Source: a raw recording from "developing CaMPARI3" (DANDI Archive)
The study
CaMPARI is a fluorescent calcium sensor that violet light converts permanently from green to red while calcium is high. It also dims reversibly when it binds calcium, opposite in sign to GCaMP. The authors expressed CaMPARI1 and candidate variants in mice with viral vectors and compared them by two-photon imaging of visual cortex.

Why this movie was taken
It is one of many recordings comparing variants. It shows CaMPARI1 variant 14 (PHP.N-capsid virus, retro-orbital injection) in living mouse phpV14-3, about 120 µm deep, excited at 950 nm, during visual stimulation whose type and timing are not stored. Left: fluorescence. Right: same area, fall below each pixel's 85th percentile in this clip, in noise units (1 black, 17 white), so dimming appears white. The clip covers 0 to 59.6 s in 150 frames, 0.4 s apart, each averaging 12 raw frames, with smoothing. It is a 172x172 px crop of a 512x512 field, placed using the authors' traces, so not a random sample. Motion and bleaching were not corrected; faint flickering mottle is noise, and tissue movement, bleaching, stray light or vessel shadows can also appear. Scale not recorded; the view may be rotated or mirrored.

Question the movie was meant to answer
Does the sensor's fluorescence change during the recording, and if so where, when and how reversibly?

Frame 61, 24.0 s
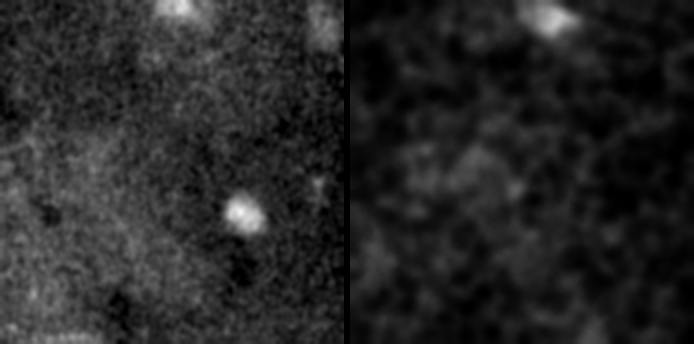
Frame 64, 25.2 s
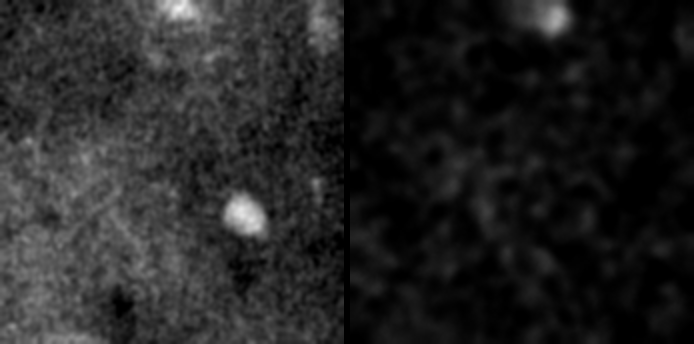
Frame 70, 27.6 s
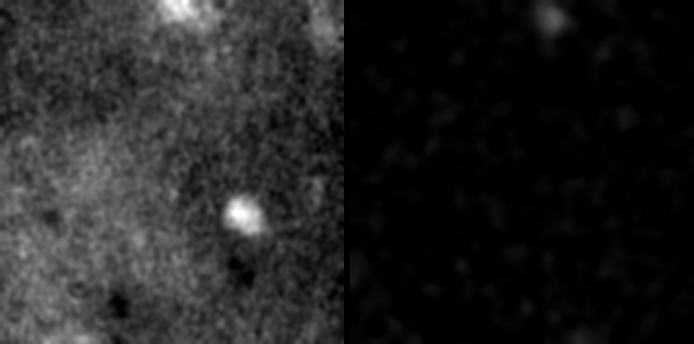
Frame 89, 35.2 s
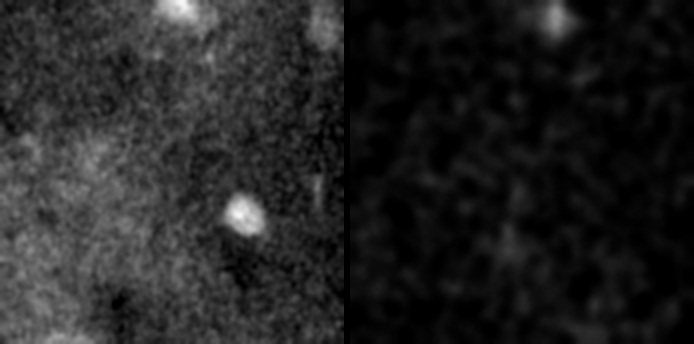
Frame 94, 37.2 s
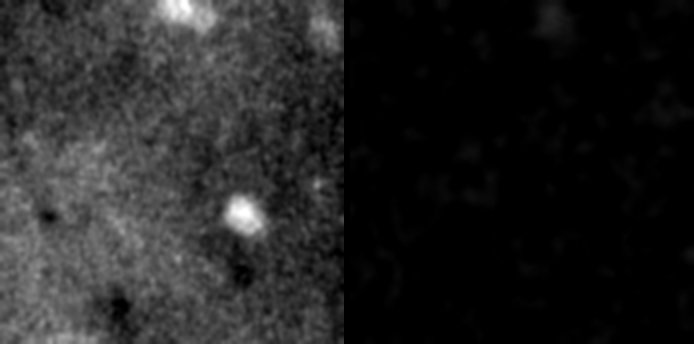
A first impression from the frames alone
The same neuropil hotspots dim in the two strongest episodes, as if hidden cells or a branching dendrite were active. Seen: at 23.6 to 24.0 s the dimming map close-up shows an inverted-V patch with a bright apex and a second spot at the end of its right limb. In the second large episode a hotspot returns at about the same apex position at 46.0 and 47.6 to 49.6 s, and the second spot returns near its earlier place at 46.0 to 48.0 s. At 49.2 to 49.6 s the apex again has an inverted-V look and outlasts much of the surrounding neuropil. Noise or a uniform blood-volume change should not repeat the same local shape more than 20 s apart. Inference: out-of-focus cell bodies, or a dendritic branch point, could be hidden in the haze and share the network event. The notes treat this region only as neuropil. Positions were judged by eye from contact sheets.

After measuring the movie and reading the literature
Neuropil dimming partly repeats; hidden branch unsupported
In one short recording from a mouse's visual cortex, the two largest dips of a calcium sensor darkened the haze between cells in partly the same pattern, largely because brighter haze loses more light, and the two spots singled out by the first reader did not behave like parts of one hidden cell or branch.

The first reader saw two spots in cell-free haze light up in the dimming map during the two largest episodes, near 24 s and 48 s, and proposed hidden cells or a branching dendrite.

What went against it comes first. With a short, nearby baseline for each of eight dips and no shared frames, only 7 of 28 pairs of corrected maps agree beyond 2 null sd. The apex spot stands out above the 95th percentile in 1 of 8 dips, and on that baseline not in episode 1 itself; its prominence there depends on which quiet frames are used. The patch holding both spots repeats no better than other patches. The second spot is early and the apex late in episode 2, and their surround-subtracted traces move together in episode 1 (r=+0.49) but oppositely in episode 2 (r=-0.50), and not together in quiet frames. These are few, smoothed frames, but they argue against one cell or branch joining the spots. The inverted V may be smoothed mottle.

A weaker version of the observation holds. The fluorescence maps of the two episodes, each with its own longer baseline, correlate at r=0.37 against about 0 for quiet-frame shams; after removing resting brightness and lateral-shift gradients the value is 0.22, or 0.14 with the nearby baselines. The pattern of one episode follows the neuropil trace in frames not used to build it (r=0.50, p=0.02, and r=0.68). My earlier versions of these last tests shared baseline frames and are withdrawn. The repeat survives when both spots are left out and is missing in the right half, so it belongs to the left haze generally.

Much of the repeat is ordinary: places with more sensor lose more light (r=0.75 and 0.79), and resting texture fades by about the same factor as the haze. The cause of the leftover pattern is untested. Uneven sensor response, small processes, slight axial movement and blood-volume shading all remain possible. The second spot is at or above the 85th percentile in 5 of 8 dips, above the 95th in 2, and injected spots show that such signals are near the detection limit.

Among other movies, 1 of 5 repeats weakly, from the same mouse; four other mice show nothing, with shallower dips.

The record reports no result and no CaMPARI3 paper was found. Coherent neuropil activity with small spatial unevenness is published for mouse visual cortex (PMC5519560). I judge this an ordinary neuropil signal in one clip, with the hidden-branch reading unsupported.

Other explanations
1. One hidden branch or cell joining apex and second spot: about 3%. For: surround-subtracted traces co-vary in the episode 1 window (r=+0.49), but the spots were chosen from that episode. Against: r=-0.50 in the episode 2 window, -0.08 in quiet frames (random pairs 0.02, sd 0.16) [21]; opposite early/late timing in episode 2 [13]; apex raised in 1 of 8 dips [29]. The windows hold only 16-18 smoothed frames.
2. Separate small processes or out-of-focus cells at single spots: about 20%, compatible with the best explanation. For: second spot at or above the 85th percentile in 5 of 8 dips, and near a locally bright resting feature (88th percentile) [29, 14]. Against: above the 95th in only 2 of 8, chosen among about ten peaks per map. Injected spots of 10 units pass z>1.9 in 58% of trials, 15 units in 88%, so single spots are near the detection limit [21].
3. Display artefact: contributes. The right panel, with its shared baseline and noise scaling, gives r=0.48; separate baselines give 0.37 [12], and short nearby ones 0.24 [29].
4. Tissue movement as main cause of the residual: about 15%. Against: drift at most 0.25 px, gradients regressed out, no brightening [4, 14, 21]. Axial movement cannot be excluded; loss of texture contrast would also fit slight defocus.
5. Blood-volume shading as a contributor: about 10%. Shading would also scale brightness. Against: the compact cell and top cell dim by different amounts [4]. No direct test.

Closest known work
Nearest: PMC5519560 (opened, passages): two-photon mouse V1 layer 2/3 neuropil is highly coherent over about 200 um, with a small spatial inhomogeneity that carries stimulus information. Same: coherent neuropil events with weak local structure. Differs: OGB/GCaMP6s, many stimulus trials, no pixel-by-pixel repeat between two events, no dimming sensor. What is left as new is only a weak repeat in one 60 s clip with a CaMPARI variant.
PMC9950142 (opened, passages): neuropil calcium follows the field potential and slow oscillations under anaesthesia; somatosensory cortex, GCaMP6f, no spatial map.
PMC9871923 (opened, passages): CaMPARI1 as a dimming dynamic sensor in V1 somata.
PMC6202339 (opened, passages): CaMPARI2; neuropil used for contamination correction (r = 0.6).

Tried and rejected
Rejected: one shared branch [13, 21, 29]; repeat of the inverted V [2, 14]; noise alone (sham maps near 0) [12]; brightness scaling alone (residual 0.14-0.22) [14, 29]; lateral drift alone [4, 14]. Withdrawn as circular: a check out-of-episode correlations and a check small-dip correlations, both with shared baseline frames; replaced by a check. A check failed with a syntax error. Positive controls: including bright cells raises map r to 0.65 [12]; injected 15-unit spots are found in 88% of trials [21]. Not run: matrix factorisation, unsmoothed raw data, z-stack (the last two are not available).
Processing: the clip and crop were chosen for a clear dip, and temporal smoothing (0.40 s) and 12-frame averaging create local correlation, but cannot alone make maps 20 s apart agree. The 3-px smoothing of the right panel shapes mottle into spots and limbs, so it could have produced the inverted V.

